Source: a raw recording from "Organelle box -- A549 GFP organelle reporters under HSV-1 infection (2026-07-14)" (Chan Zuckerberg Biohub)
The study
Live A549 human lung adenocarcinoma cells, each well carrying one GFP-tagged organelle marker, were left uninfected or infected with mCherry-tagged herpes simplex virus 1 (MOI 3) and imaged on a spinning-disk confocal every 3 h.

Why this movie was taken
It is one uninfected control field (well A5) among 18 control and 32 infected fields filmed with this marker, collected so that organelles can be compared with and without infection. It was not chosen for what it shows. Top left: GFP-tagged PNPLA2, a lipid droplet marker, as a maximum projection that may not span the whole cell depth. Top right: label-free phase, one plane. Bottom left: the virus's mCherry channel, one plane; no virus was added to this well. Bottom right: Hoechst (DNA), one plane, so nuclei at other heights may look blurred. Seven frames, 0 to 18 h after virus was added to the infected wells; 0.351 µm per pixel in the archive's caption. Fluorescence is shown at gamma 0.7 with fixed contrast and can saturate; bleaching, drift and focus are uncorrected. Cells can move, divide or detach unseen between frames.

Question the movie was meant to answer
Without virus, how do the PNPLA2 signal, the cells and their nuclei look over 18 h, and does anything change?

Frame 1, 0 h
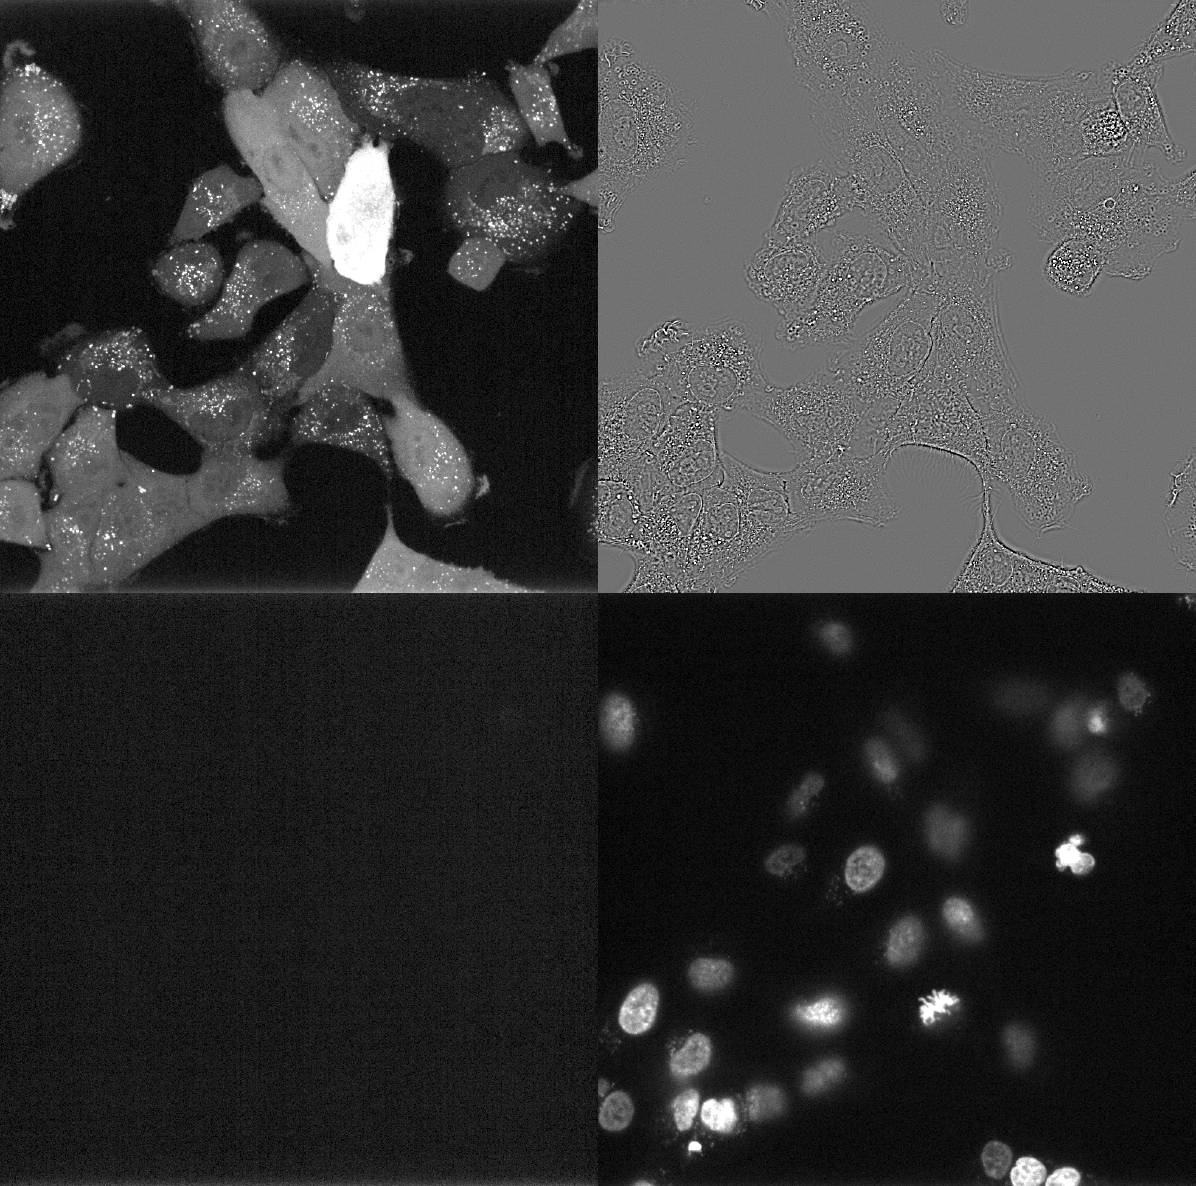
These are A549 cells, a lung adenocarcinoma line with some alveolar type II character. They store triglyceride in lipid droplets, and PNPLA2 (ATGL) is the lipase that starts its breakdown. In other work, its activity is raised by ABHD5 and blocked by G0S2 (PMC3198459) and depends on access to the droplet surface, so marker position does not measure lipolysis. The wider experiment asks whether HSV-1 remodels this organelle; this uninfected well supplies the baseline of growth, death and droplet change over 18 h.

At the start, PNPLA2 occupies two pools: small puncta, probably droplet-associated and often clustered beside the nucleus, and a diffuse cytoplasmic pool. Their balance differs between neighbours, and one cell saturates the display, probably from high expression, which hides any puncta inside it.

The cells are spread and joined in loose islands, covering about half the field. The population is cycling: one cell has condensed chromosomes with projecting arms, consistent with prometaphase, and a neighbour's dense, irregular DNA may also be mitotic. Some death is already present without virus. A small, rounded, granular cell contains lobed, compact, saturating DNA that looks apoptotic, and a second dense granular body holds a smaller, less intense DNA spot. In the lower-left island a saturating DNA body about 3.5 µm across sits beside an intact nucleus, either a micronucleus or a fragment of a dead cell. The mCherry channel shows no cellular signal, as expected.

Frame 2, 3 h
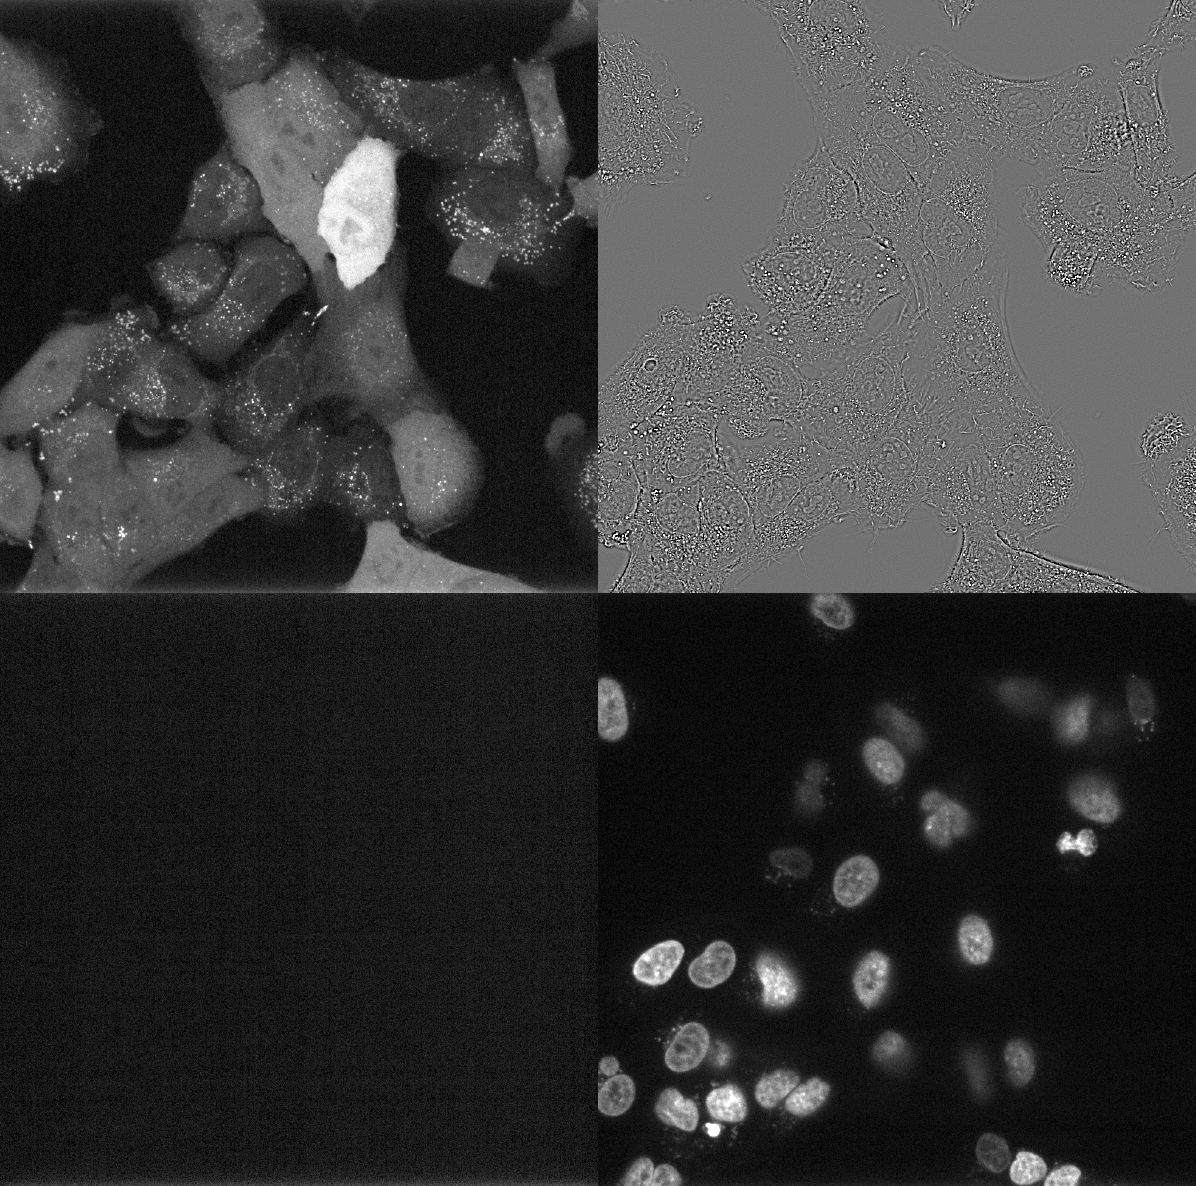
The prometaphase cell has probably finished dividing. Its condensed chromosomes are gone, and two smaller cells with dim diffuse PNPLA2 and many puncta now lie where it was and just beyond, each over a blurred interphase-like nucleus. Both carry puncta, so the droplet-associated pool seems to have been shared between them, probably by passive partitioning of droplets with the cytoplasm. The pair and their neighbours now occupy open space along the island's edge. The neighbour suspected of mitosis still has one textured, kidney-shaped nucleus, with PNPLA2 puncta clustered in its concavity, so it was more likely in interphase all along.

The apoptotic-looking cell remains attached with compact, lobed DNA. The second granular body is still there too, now looser and wedged between two living cells, but its DNA spot has faded to a blur; that fits a corpse losing its DNA, or one shifted out of the Hoechst plane.

The punctate PNPLA2 pool has weakened across the field: bright puncta fall from about 26 to 16 per 1,000 µm² of cell, a larger drop than in the diffuse pool. The measured puncta are no wider, so blur alone is unlikely; droplet consumption, release of the lipase into the cytoplasm or unequal bleaching could each explain it. The brightest cell saturates less and its nucleus now looks lobed, though nuclei are sharper across the field, so the lobing may simply have come into focus.

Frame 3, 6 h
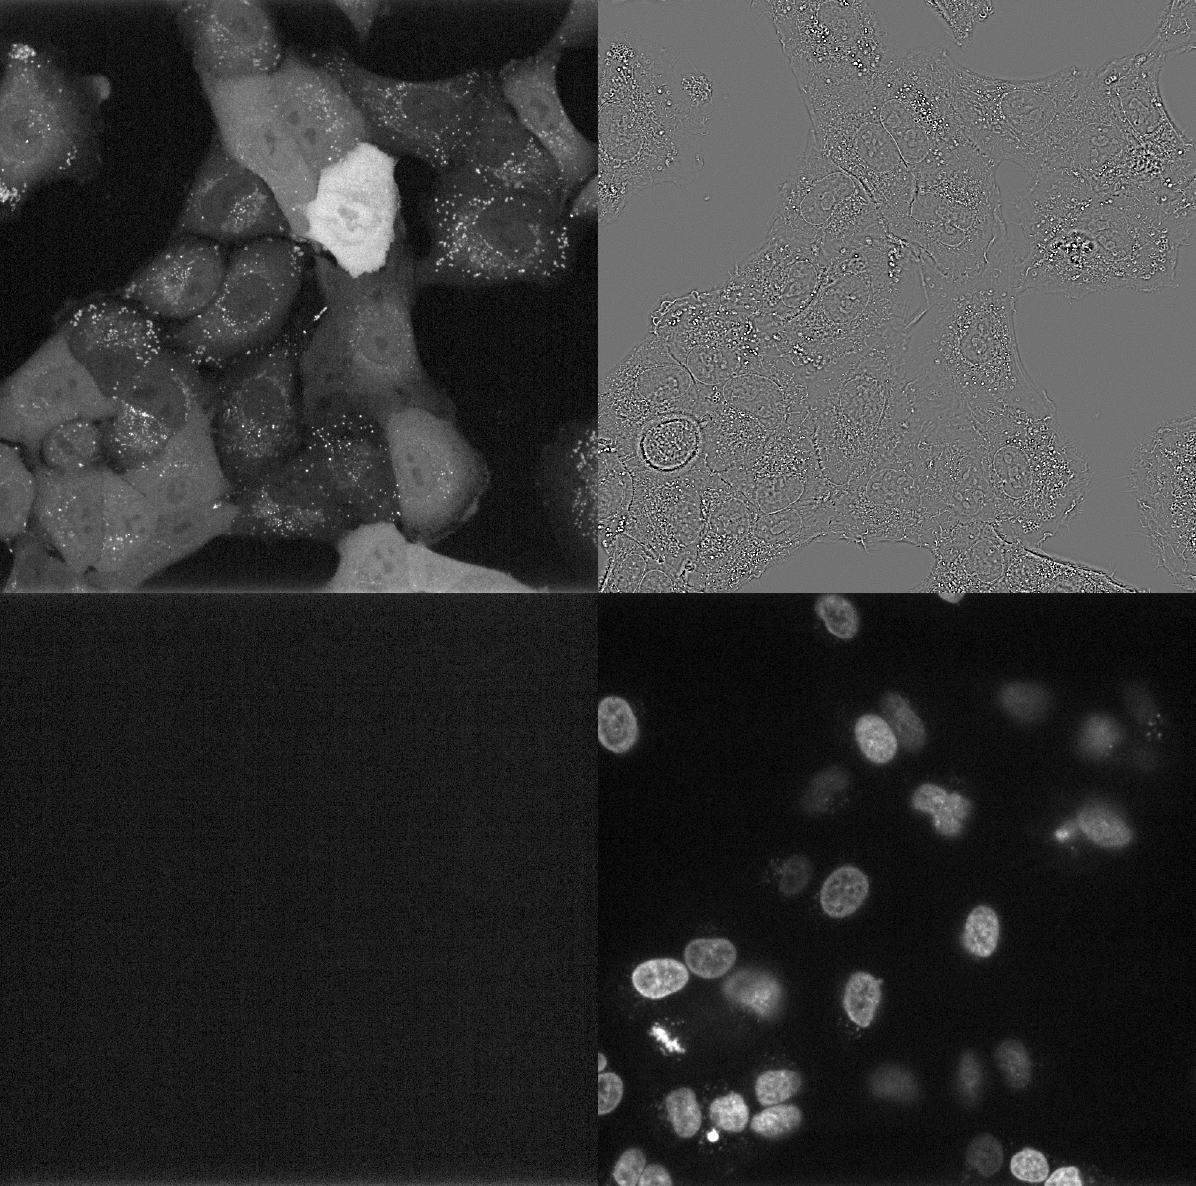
A second cell has entered mitosis. An interphase nucleus in the lower-left island has been replaced by a compact, ragged bar of chromosomes, consistent with a metaphase plate seen edge-on, in a cell rounded up with a sharp phase border. Its PNPLA2 is still both diffuse and in small puncta, so some of the punctate pool persists into mitosis. This supports, but does not prove, droplets being passed on at division. Nearby cells have spread or shifted to close a small gap in the island.

Death continues in parallel. The apoptotic-looking cell's large DNA lobes have been reduced to a small bright spot, and its PNPLA2-positive body is gone. A dense granular clump now overlies the neighbour, which may be engulfing the remains, although debris resting on top would look similar. Epithelial cells can clear apoptotic neighbours in other systems (PMC7448217). The other granular body persists among its neighbours without a distinct DNA spot. At the field's right margin, a rounded lobe with faint PNPLA2 and no visible DNA has given way to a broad, thin cell edge; it was more likely a ruffled or retracted margin that has spread again than a cell that was lost.

The brightest PNPLA2 cell keeps its lobed nucleus, so that shape is probably real rather than a focus effect. Most other cells keep their mix of puncta and diffuse signal.

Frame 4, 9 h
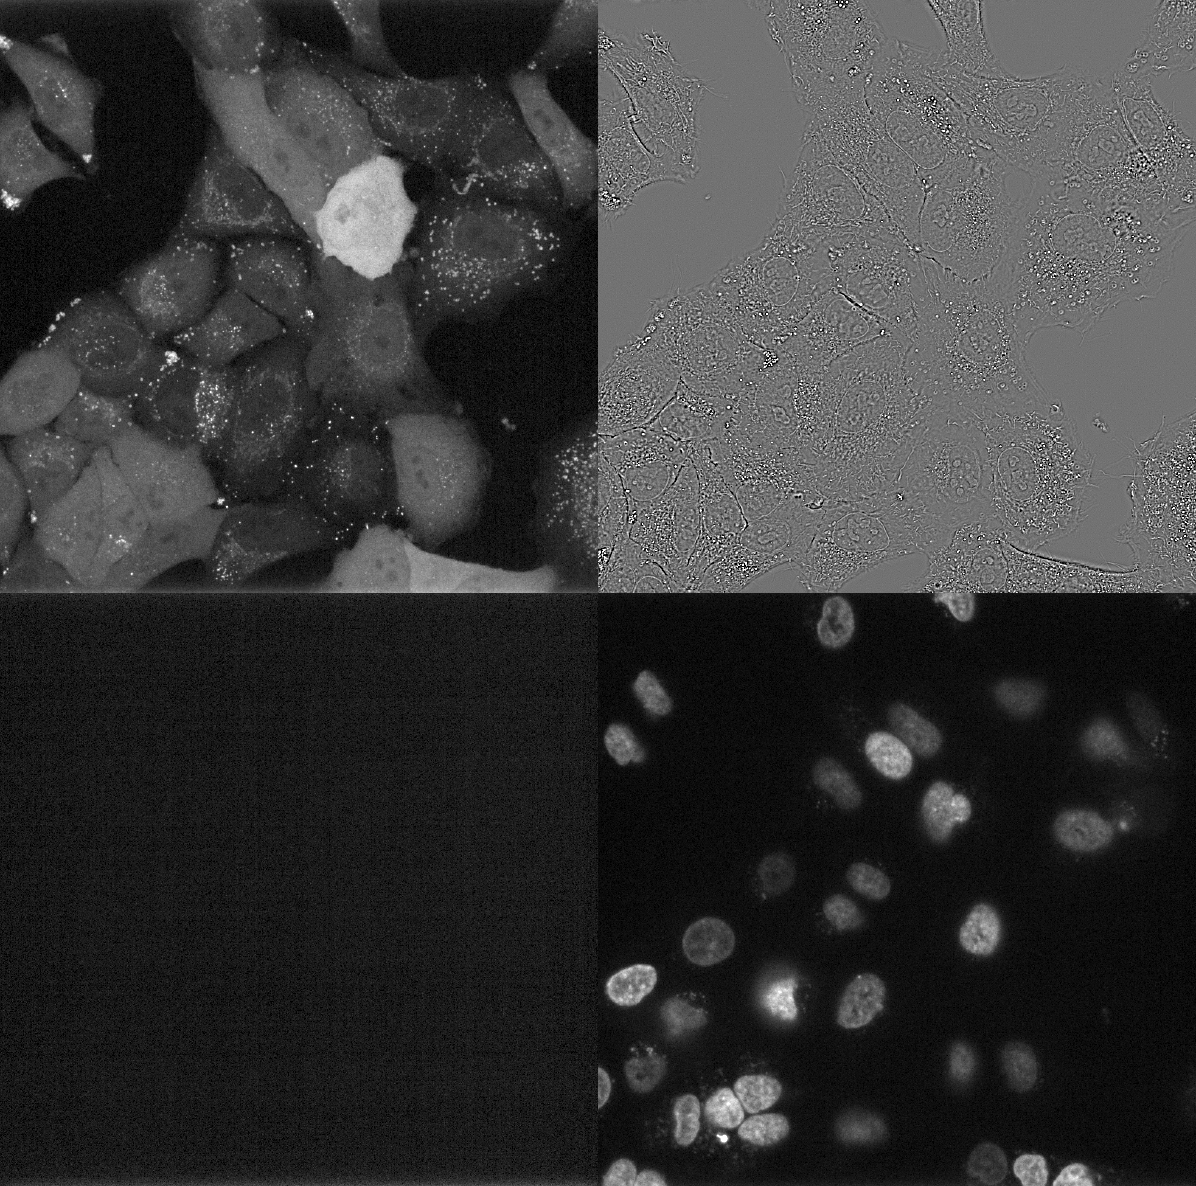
Proliferation dominates this interval. The metaphase cell has flattened, and its chromosome bar has been replaced by two dim interphase-like nuclei in adjoining cells, so it probably completed division. Two more cells, both in interphase at 6 h, have apparently passed through mitosis unseen: the large cell at the left edge and one mid-island are each replaced by a pair with smaller nuclei and a sharp phase border between them. PNPLA2 puncta are present in the daughters but unevenly. The left-edge pair has few central puncta and dense patches at the cell tips. Its parent already held most puncta in clusters at its margins, so the daughters probably inherited that arrangement, and the patches coincide with granules in phase, as droplets would.

The kidney-shaped nucleus is deeply notched, with a dense PNPLA2 cluster filling the notch. Its DNA signal has only returned to about the 0 to 3 h level, so the dimmer 6 h view was probably a matter of focus rather than the start of condensation. A cluster also filled the concavity at 3 h, when it faced the other way, so the packed droplets and the organelles around them may be indenting the nucleus.

The granular clump and its fainter DNA spot now lie on the opposite side of the neighbour's nucleus. That fits engulfed remains being moved, but does not exclude debris carried on top.

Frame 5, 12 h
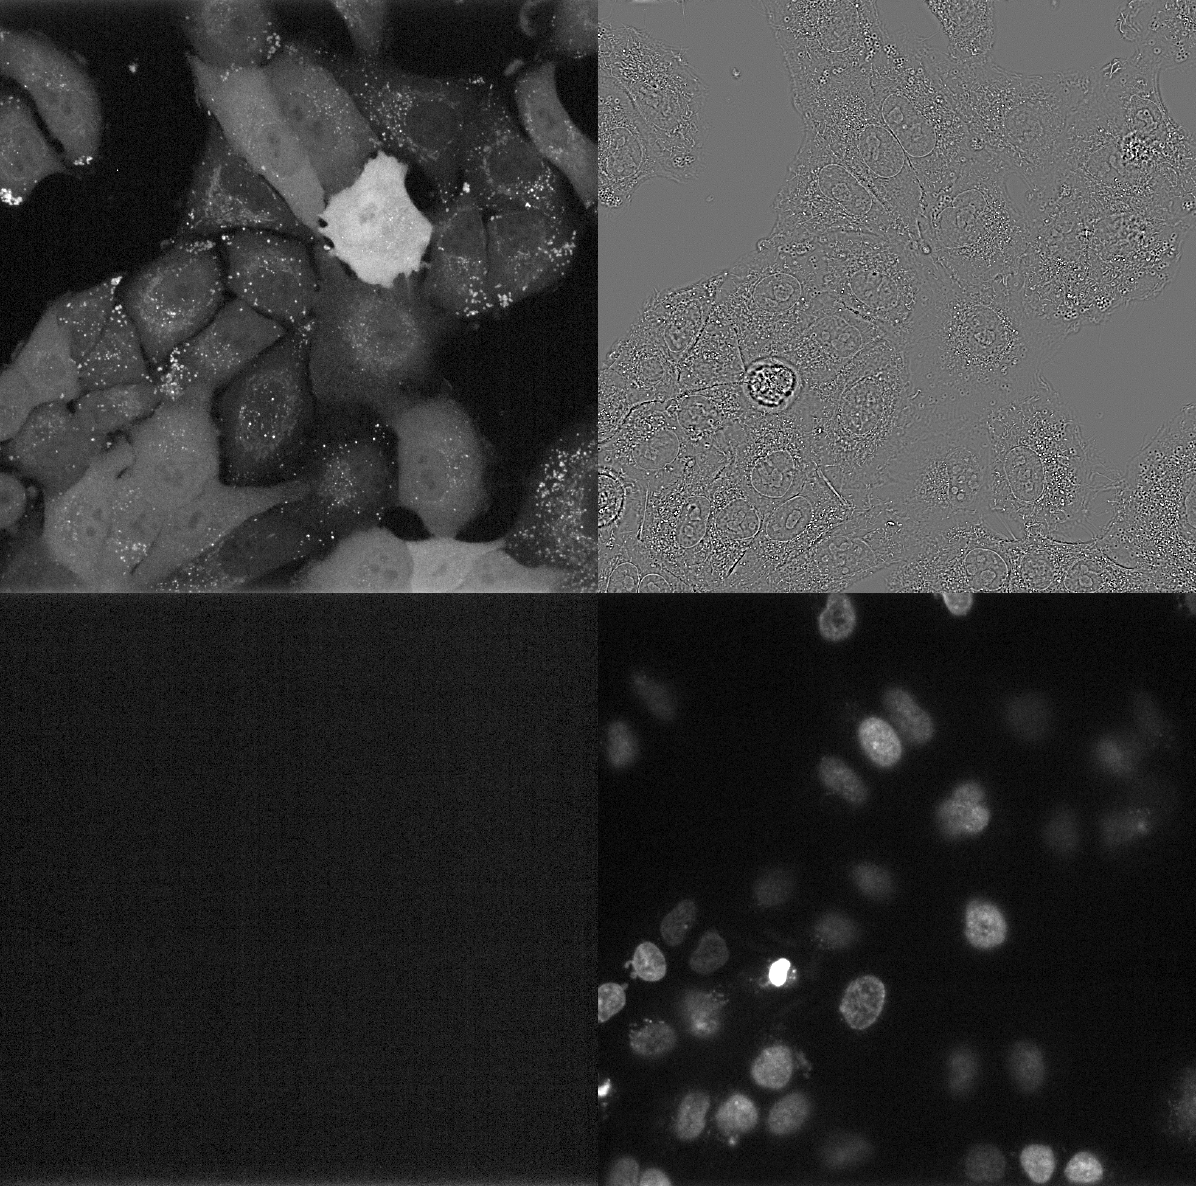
Cell gain and loss now run side by side. Three interphase cells from 9 h have apparently divided unseen: the puncta-rich cell at the island's right, the one with the large round nucleus at the left and its bright-nucleus neighbour are each replaced by a pair with smaller nuclei. In the right-hand pair, PNPLA2 puncta lie mostly at the outer margins, away from the shared border, so both daughters probably inherited droplets. The parent carried the suspected engulfed remains, and a DNA spot persists in one daughter, favouring uptake without excluding debris on top.

The kidney-shaped-nucleus cell has probably begun to die. It has become a small, round, granular body, its DNA packed into about half the former nuclear area, saturating and with nearby specks, and PNPLA2 puncta remain clustered there. Pyknosis fits better than metaphase, though mitosis is not excluded. One daughter of the earlier metaphase cell, next to this body, shows a brighter DNA mass about 5 µm across at one side of its nucleus, with granular material over it in phase. A micronucleus or engulfed debris would fit, but blur leaves this open. The small saturating DNA body in the lower-left island has dimmed to a faint spot, by breakdown or by leaving the focal plane. A rounded cell at the left edge also has compact DNA, either mitotic or dying.

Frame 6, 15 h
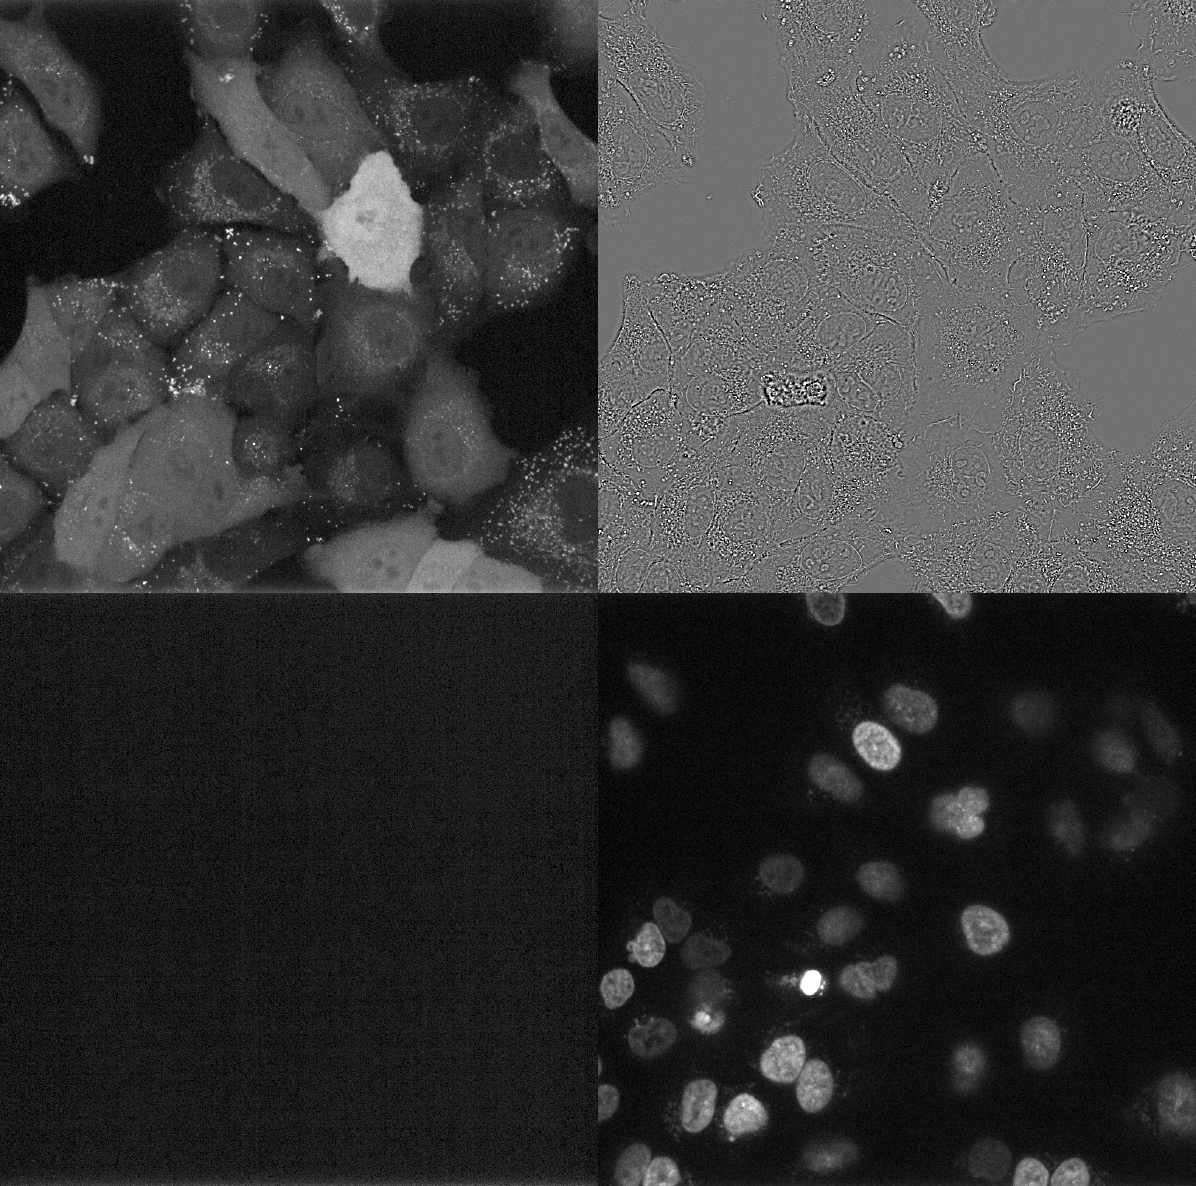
The dying cell has stayed dead-looking rather than dividing: its DNA is still one saturating mass with a trail of specks, and its granular body has been squeezed into a short bar between neighbours, which supports pyknosis over metaphase. PNPLA2 puncta still cluster there, so that signal may belong to the corpse or to the cells around it. The DNA mass in the neighbouring metaphase daughter is now distinct: a compact, roughly 5 µm core abuts its dim, intact nucleus beneath a granular patch, which favours engulfed dead-cell DNA, with a micronucleus possible. The rounded left-edge cell looks different: a flatter cell with an interphase-like nucleus now lies there, so it was more likely mitotic.

Beside the corpse, the large cell with one oval nucleus has been replaced by a compact cell region containing two abutting nuclei or lobes and, next to it, a small rounded cell with puncta and granules but no visible nucleus. A division that left both nuclei on one side of a misplaced cleavage would fit; so would an ordinary division with an unrelated cell arriving, its nucleus outside the Hoechst plane.

The DNA spot in the right-hand daughter is no longer distinct, but a granular clump remains there, so DNA digestion or defocus is likelier than full clearance.

The living cells have flattened together, closing dark gaps mid-island. Both PNPLA2 pools persist, but puncta have dimmed a little more than the diffuse signal since 12 h.

